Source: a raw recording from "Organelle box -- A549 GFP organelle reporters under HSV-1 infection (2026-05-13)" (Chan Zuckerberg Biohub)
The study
Live A549 human lung adenocarcinoma cells, each well carrying one of eight GFP organelle markers, are left uninfected or given mCherry-tagged herpes simplex virus 1 (HSV-1) at MOI 3 and imaged on a spinning-disk confocal every 3 h.

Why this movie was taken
It is one of 16 fields of infected well C5; 9 fields of well D5 are the uninfected control for this marker. The collection records organelles, cell shape, nuclei and virus signal together; nobody chose this field for what it shows. Top left: GFP-tagged RAB11A (recycling endosomes), maximum projection that may not span the cells' whole depth. Top right: label-free phase, one plane, reconstructed from brightfield. Bottom left: virus mCherry, which fills infected cells, one plane. Bottom right: Hoechst (DNA), one plane. Eight frames: 0, 3, 6, 9, 12, 15, 18 and 21 h after virus was added; 0.352 µm per pixel. Contrast is fixed, fluorescence has gamma 0.7 and the brightest parts can saturate. Bleaching, drift and focus are uncorrected. Cells can move, divide or detach unseen between frames. Fields of one well may overlap and are not independent replicates.

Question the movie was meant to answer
Do RAB11A signal, cell shape, nuclei and virus mCherry change over 21 h after virus addition and, if so, when, in which cells, and how does this compare with uninfected cells?

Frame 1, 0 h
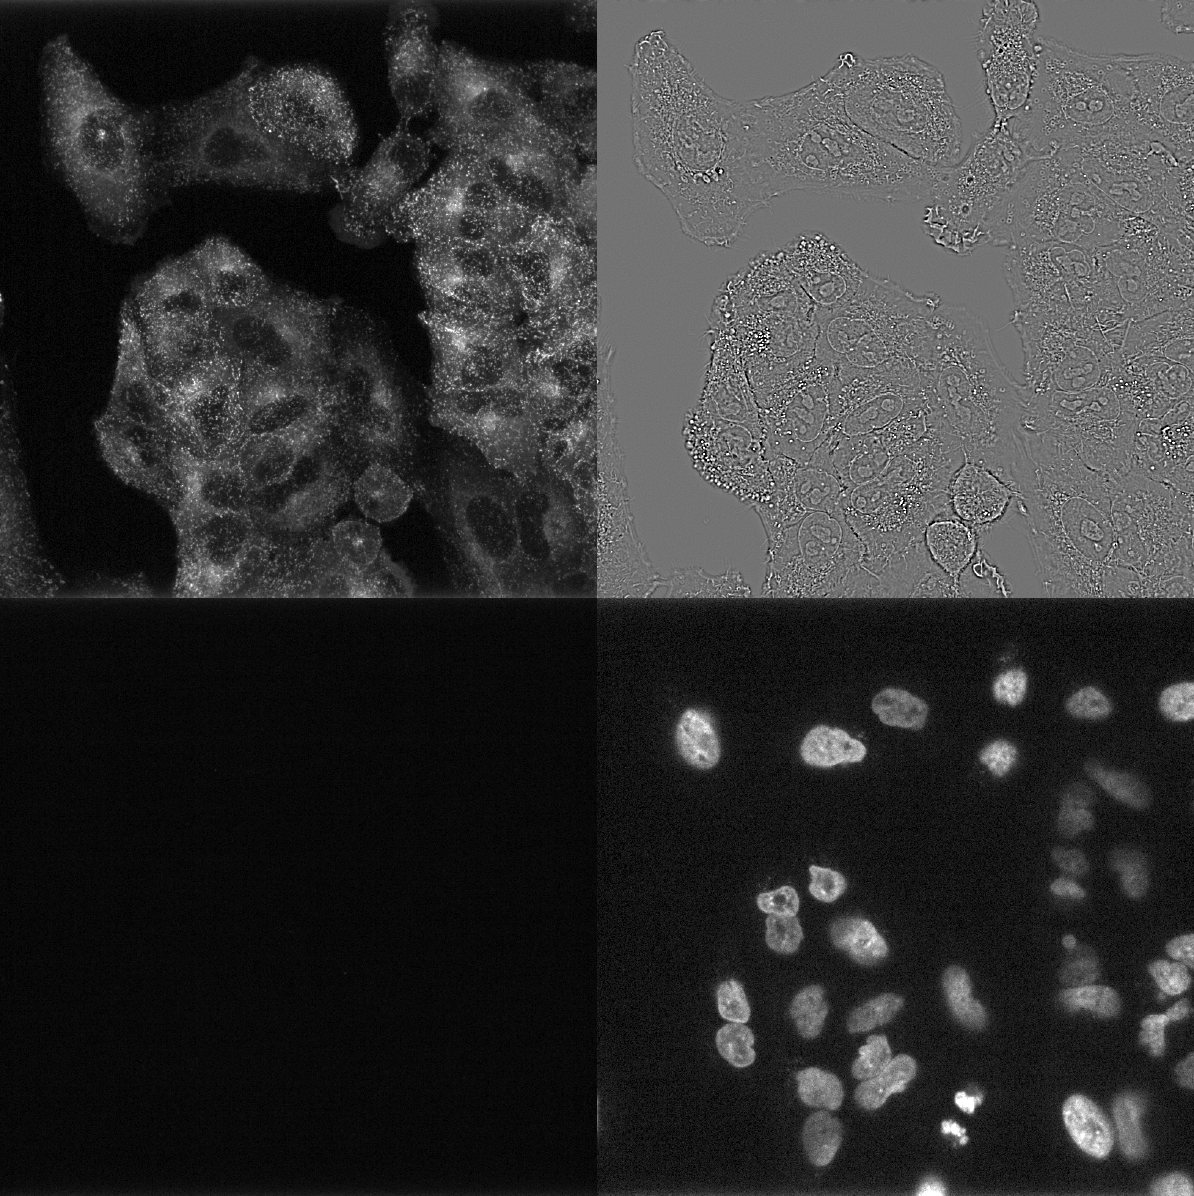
These A549 lung epithelial cells are in their starting state: attached, mostly spread, and with no viral gene product detectable. They grow as cohesive islands with a few cells bridging the gaps, and phase contrast resolves intact nuclei with nucleoli. RAB11A is a small GTPase on recycling endosomes, which return internalised receptors and membrane to the cell surface. Its GFP signal forms scattered puncta, many gathered in a brighter patch beside the nucleus, probably the pericentrosomal recycling compartment. Puncta number and brightness already vary between neighbours, so later changes must be judged cell by cell.

Two adjacent rounded cells below the central island have small, bright, clumped DNA and a central RAB11A focus. They are probably daughters finishing division, though dying cells could look similar. Dimmer nuclei in the right-hand island may simply lie outside the single Hoechst plane.

HSV-1 delivers its genome to the nucleus, expresses genes in a cascade, replicates its DNA there and acquires its final envelope from cytoplasmic membranes; other work implicates RAB11 in that last step. The absence of mCherry fits the time needed for entry and expression, and cannot show which cells have taken up virus. The experiment asks whether infection reorganises this recycling system, nuclei and cell shape.

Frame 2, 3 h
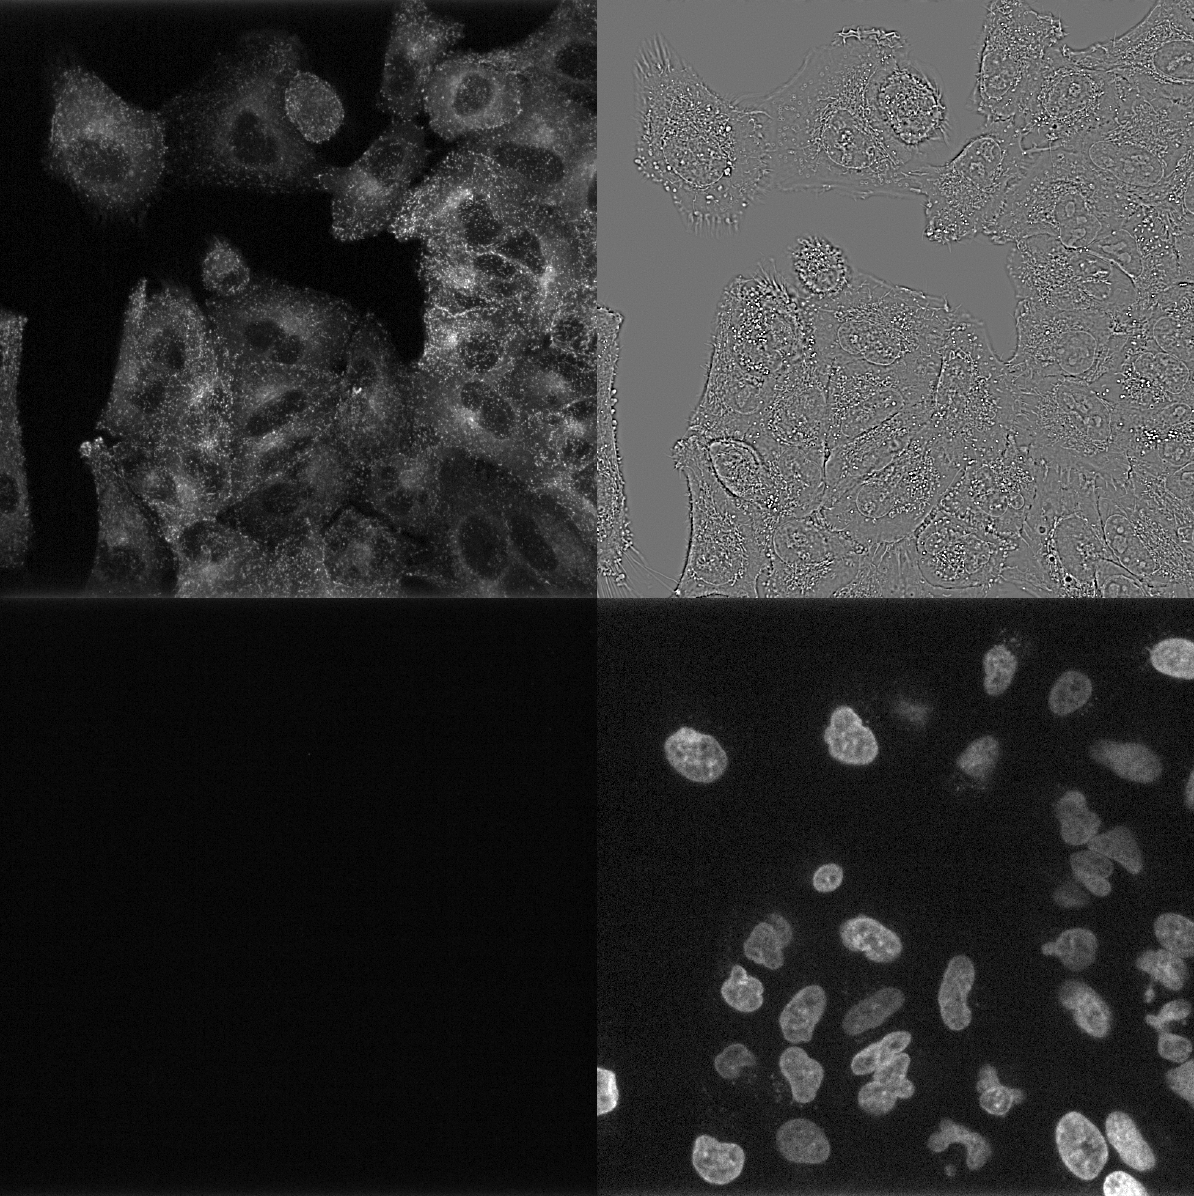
The field shows no detectable mCherry yet, so any virus that has entered has not made enough reporter to identify an infected cell. The two rounded cells below the central island have flattened back into the layer, and their clumped DNA has opened into irregular, lobed nuclei, one with a small DNA fragment beside it. That recovery supports the tail end of division rather than death.

Elsewhere, cells at free edges are beginning to retract. The punctate RAB11A-rich cell in the upper group has rounded up, as has one at the top edge of the central island, whose nucleus is now small and oval but without condensed chromosomes. The upper group's left cell has drawn in slightly and left short radiating fibres, and some left-edge cells of the central island have thickened margins. Most cells are still spread. Uninfected fields do not gain this phase texture by 3 h, so ordinary motility or mitosis is unlikely to explain all of it. Without mCherry, infection still cannot be assigned to any one cell.

RAB11A still forms scattered puncta and juxtanuclear patches, so recycling endosomes show no field-wide reorganisation.

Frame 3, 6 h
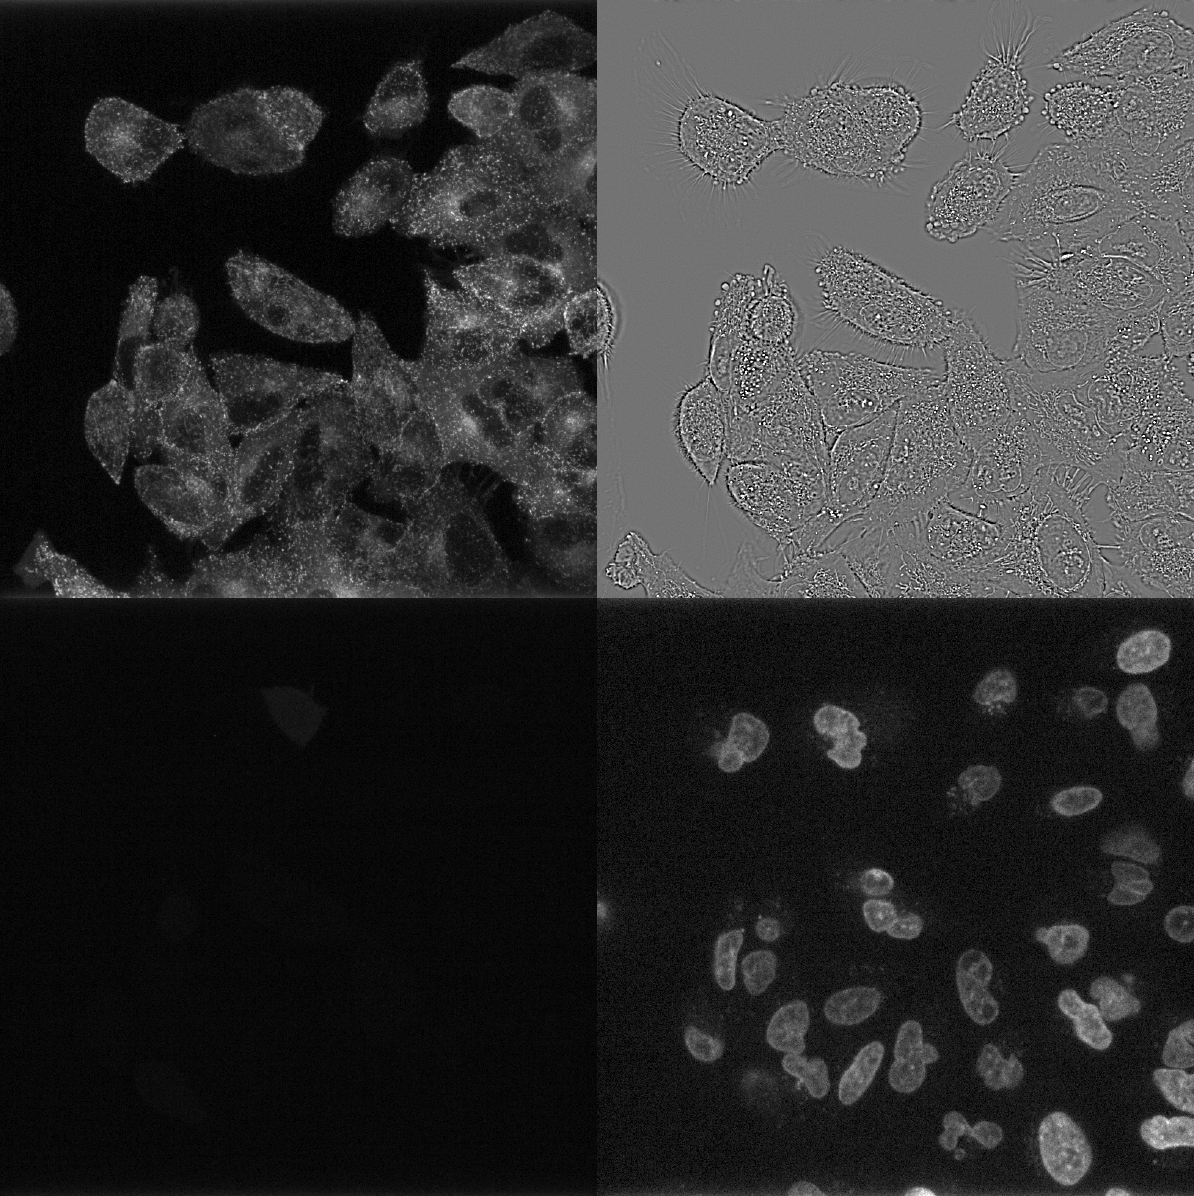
Infection has become detectable, and cells at free edges are losing their spread shape. The punctate RAB11A-rich cell in the upper group, already rounded at 3 h, now carries faint mCherry, so early infection is a better explanation for its rounding. A few contracted cells of the central island show signal barely above background.

Many more cells have contracted than glow. Both spread cells of the upper group and several island-edge cells have pulled in, leaving radiating retraction fibres, while much of the right-hand island stays flat. Cell cover falls from 69% to 58% of the field since 3 h, whereas two uninfected fields stay close to 90% covered, so culture or imaging stress is an unlikely cause. HSV-1 is known to weaken adhesion and remodel the cytoskeleton, and probably many of these cells are infected below reporter detection.

A few nuclei have DNA emphasised at the rim and darker interiors. This could be the start of viral replication compartments displacing chromatin, but such nuclei are no commoner here than in uninfected fields, and the focal plane could contribute.

RAB11A puncta persist, but several contracted cells have a hazier signal and less distinct juxtanuclear patches. Contraction stacks endosomes in the projection, so rerouted recycling cannot be inferred.

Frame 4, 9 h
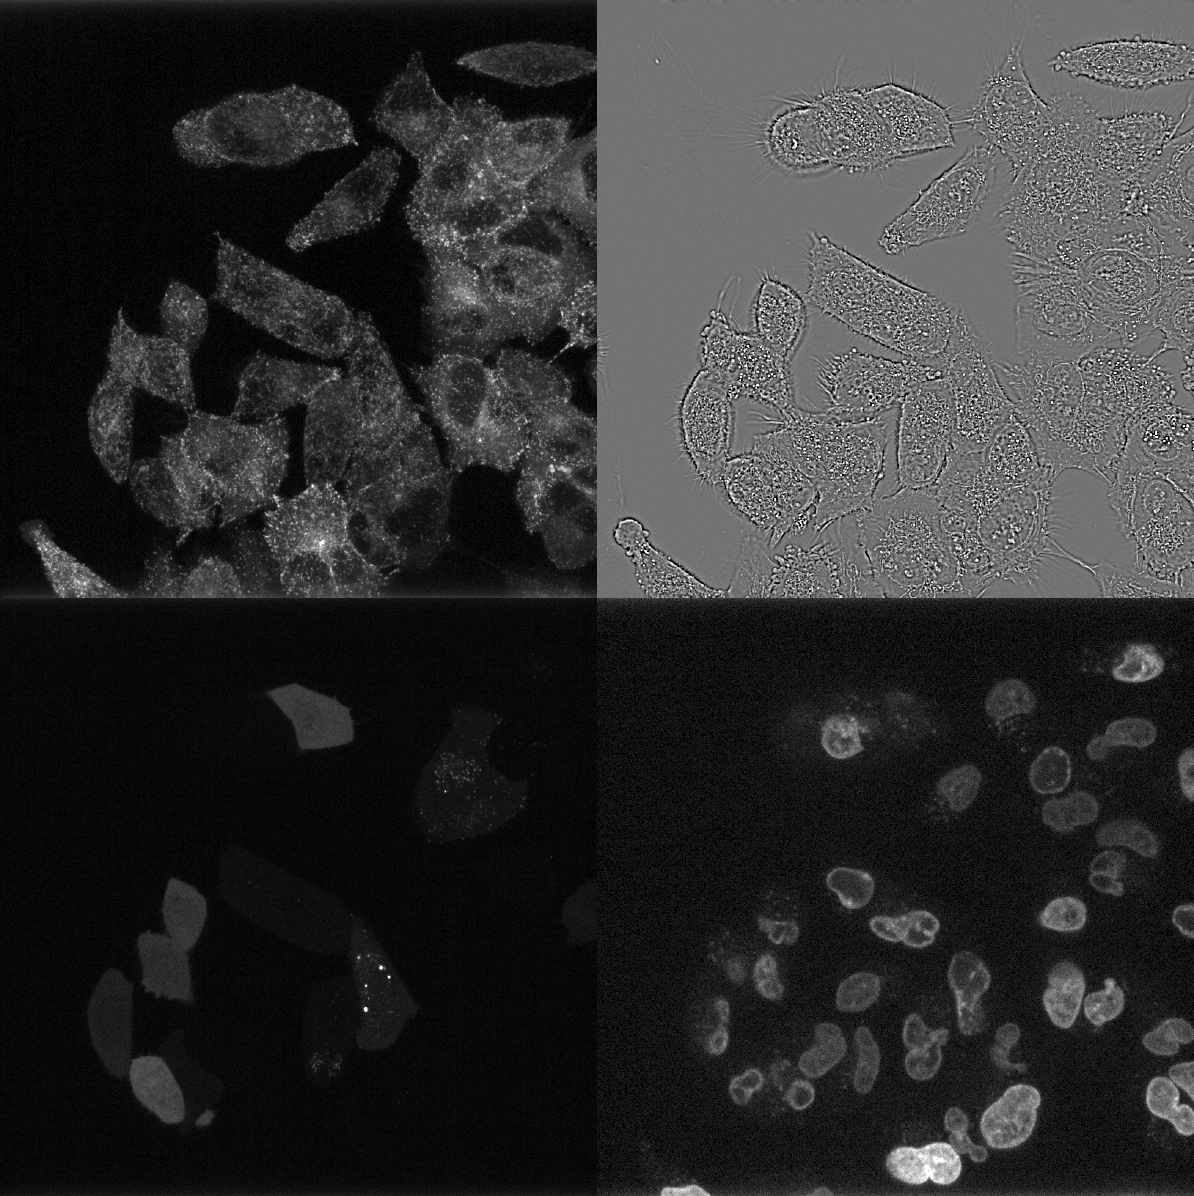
Viral gene expression has risen sharply in cells already faintly positive at 6 h and has become detectable in neighbours. mCherry has risen about fivefold in the punctate upper-group cell and more than tenfold in left-edge cells of the central island, while others glow weakly or remain negative, so infection is asynchronous. Some dim cells also contain mCherry puncta; aggregation or endolysosomal accumulation could explain them, but they cannot be read as virions.

The central island is opening into clefts as positive cells narrow. Yet one contracted cell near the top of the right-hand island has re-spread without visible mCherry, so contraction can reverse and does not by itself mark an expressing cell. Uninfected fields keep closing their gaps over the same hours, so the opening of this layer is still best explained by infection.

Chromatin forms rims around darker interiors in about a quarter of nuclei, clearly more than at 6 h or in uninfected fields, consistent with expanding replication compartments, though some lie in cells without obvious mCherry.

Several positive cells have fine, dispersed or streaky RAB11A without a clear juxtanuclear focus, while a negative cell below the island retains a bright one. Infection may be dispersing recycling endosomes, but baseline variation and altered cell thickness remain alternatives.

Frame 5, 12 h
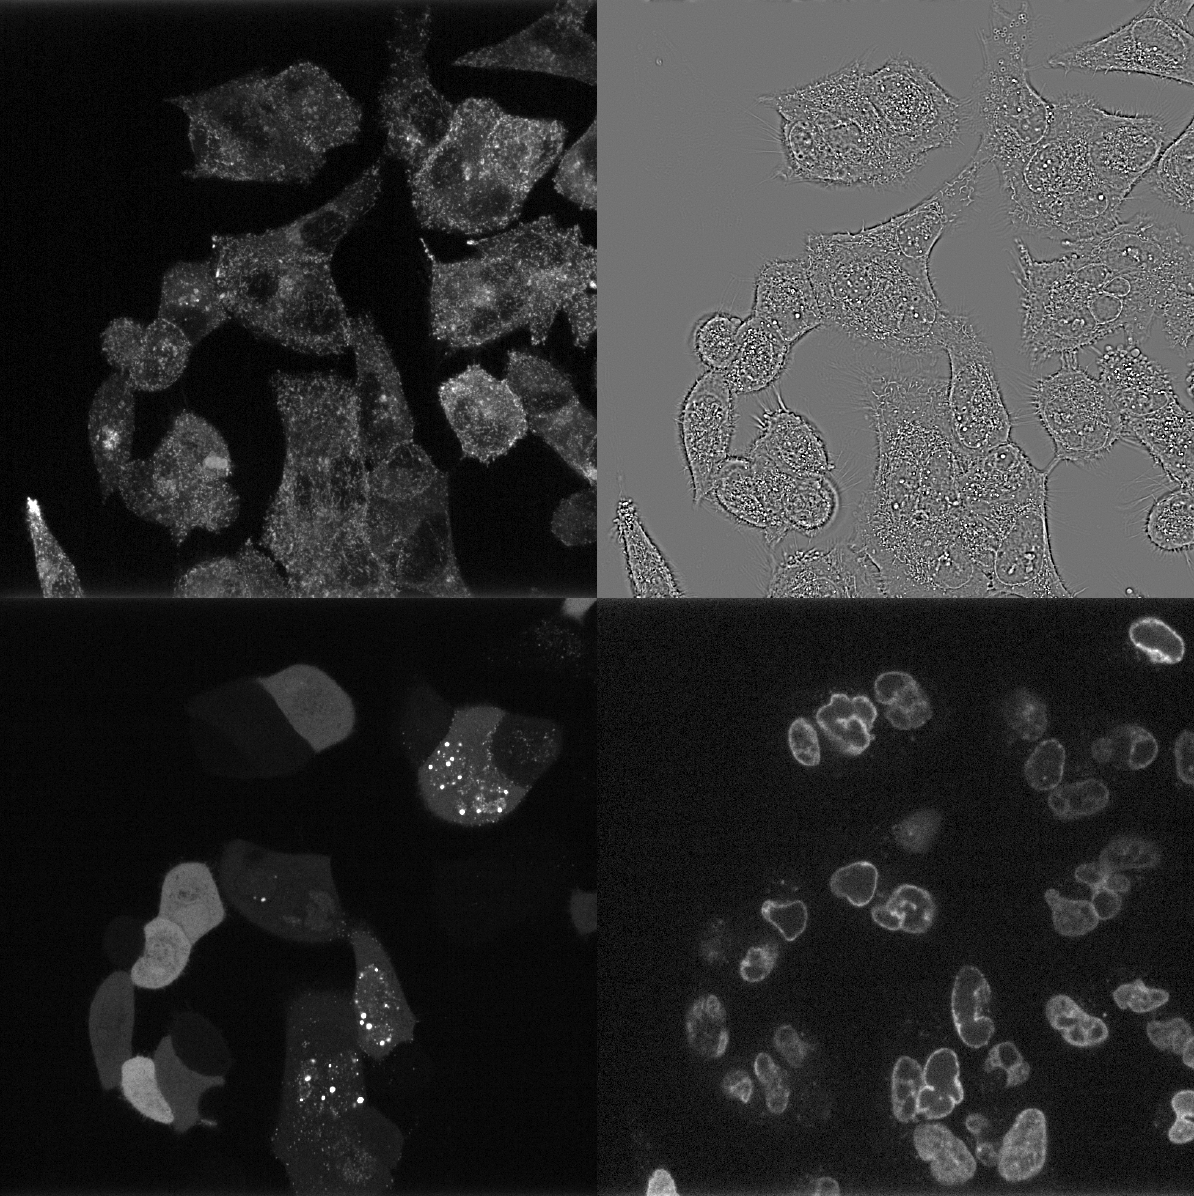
Infection is spreading through the expression programme of more cells, and their adhesion is becoming disordered. mCherry has roughly doubled to tripled in the left-edge cells and become detectable in both other cells of the upper group, very faintly in its left one, and in a broad cell at the base of the central island. The upper group's first responder has barely brightened since 9 h, so it has already levelled off. Bright mCherry inclusions are larger in several cells; reporter aggregation or endolysosomal accumulation remains possible.

Several positive left-edge cells have rounded into compact clusters, and the right-hand island has split apart. Yet the upper group has broadened despite mCherry, while a contracted, RAB11A-rich cell in the right-hand island lacks it, so shape still does not report infection reliably.

Hoechst now outlines sharp rims around dark interiors in several positive cells, strengthening the case for viral compartments marginalising chromatin.

RAB11A remains fine and dispersed in many cells, but the elongated left-edge cell has gained a bright cluster, a rounding neighbour has coarser puncta, and the lower rounded cluster holds a large, smooth RAB11A body about 5 µm across. This corrects my 9 h suggestion of simple dispersal: recycling membranes may also coalesce as infection advances, although rounding stacks signal in the projection.

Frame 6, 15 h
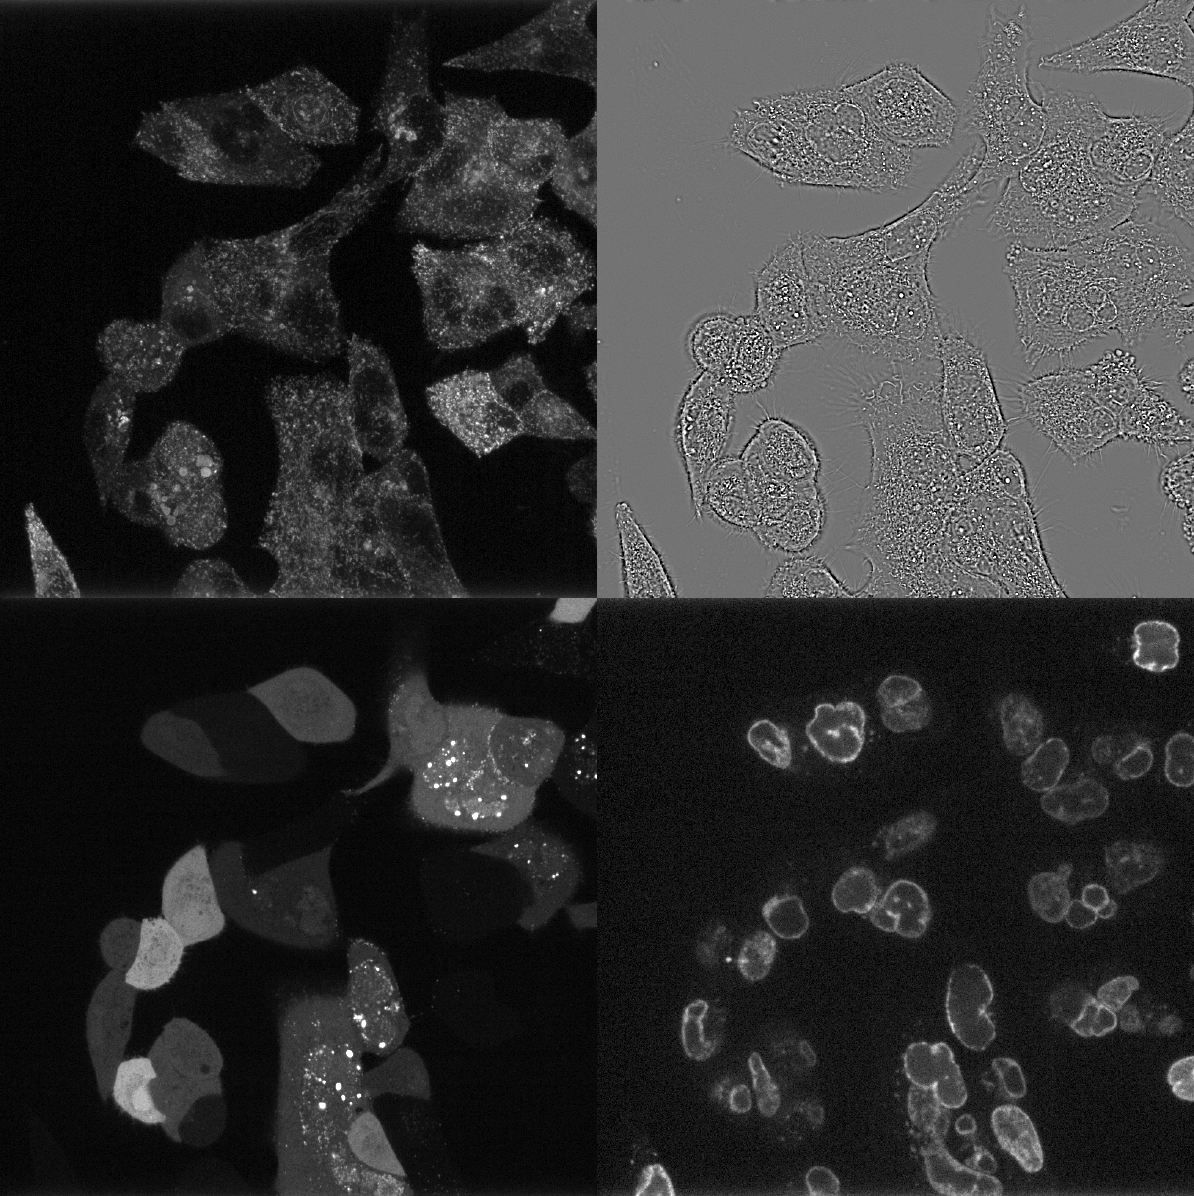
Infection is recruiting further cells into detectable viral expression, while the early responders slow down. The brightest left-edge cells gain only about a quarter to a half since 12 h, after doubling or more in the previous interval, and the upper group's first responder stays level. It levels off at about a quarter of the brightest left-edge cell, so cells differ in how much reporter they make as well as when. mCherry has risen steeply in the bridging cell beside the right-hand island, the upper group's left cell, one right-hand-island cell and dim members of the rounded left-edge clusters. The upper group's middle cell stays nearly dark. Late expression or cell-to-cell spread could explain these additions; in other single-cell work onset already varied by more than 3 h within one synchronised infection (PMC5671993).

In the right-hand island, mCherry puncta line the border between two positive cells more clearly than at 12 h. This could reflect vesicle traffic toward the junction, but does not demonstrate virus transfer.

RAB11A has formed coarser bodies in a rounded cluster and a bright juxtanuclear spot in the bridging cell, supporting local coalescence. A RAB11A-rich cell of the right-hand island has re-spread and also has coarse puncta; its mCherry is only just detectable, so endosome coarsening need not wait for strong reporter.

Rimmed nuclei persist, and retained diffuse mCherry argues against widespread lysis.

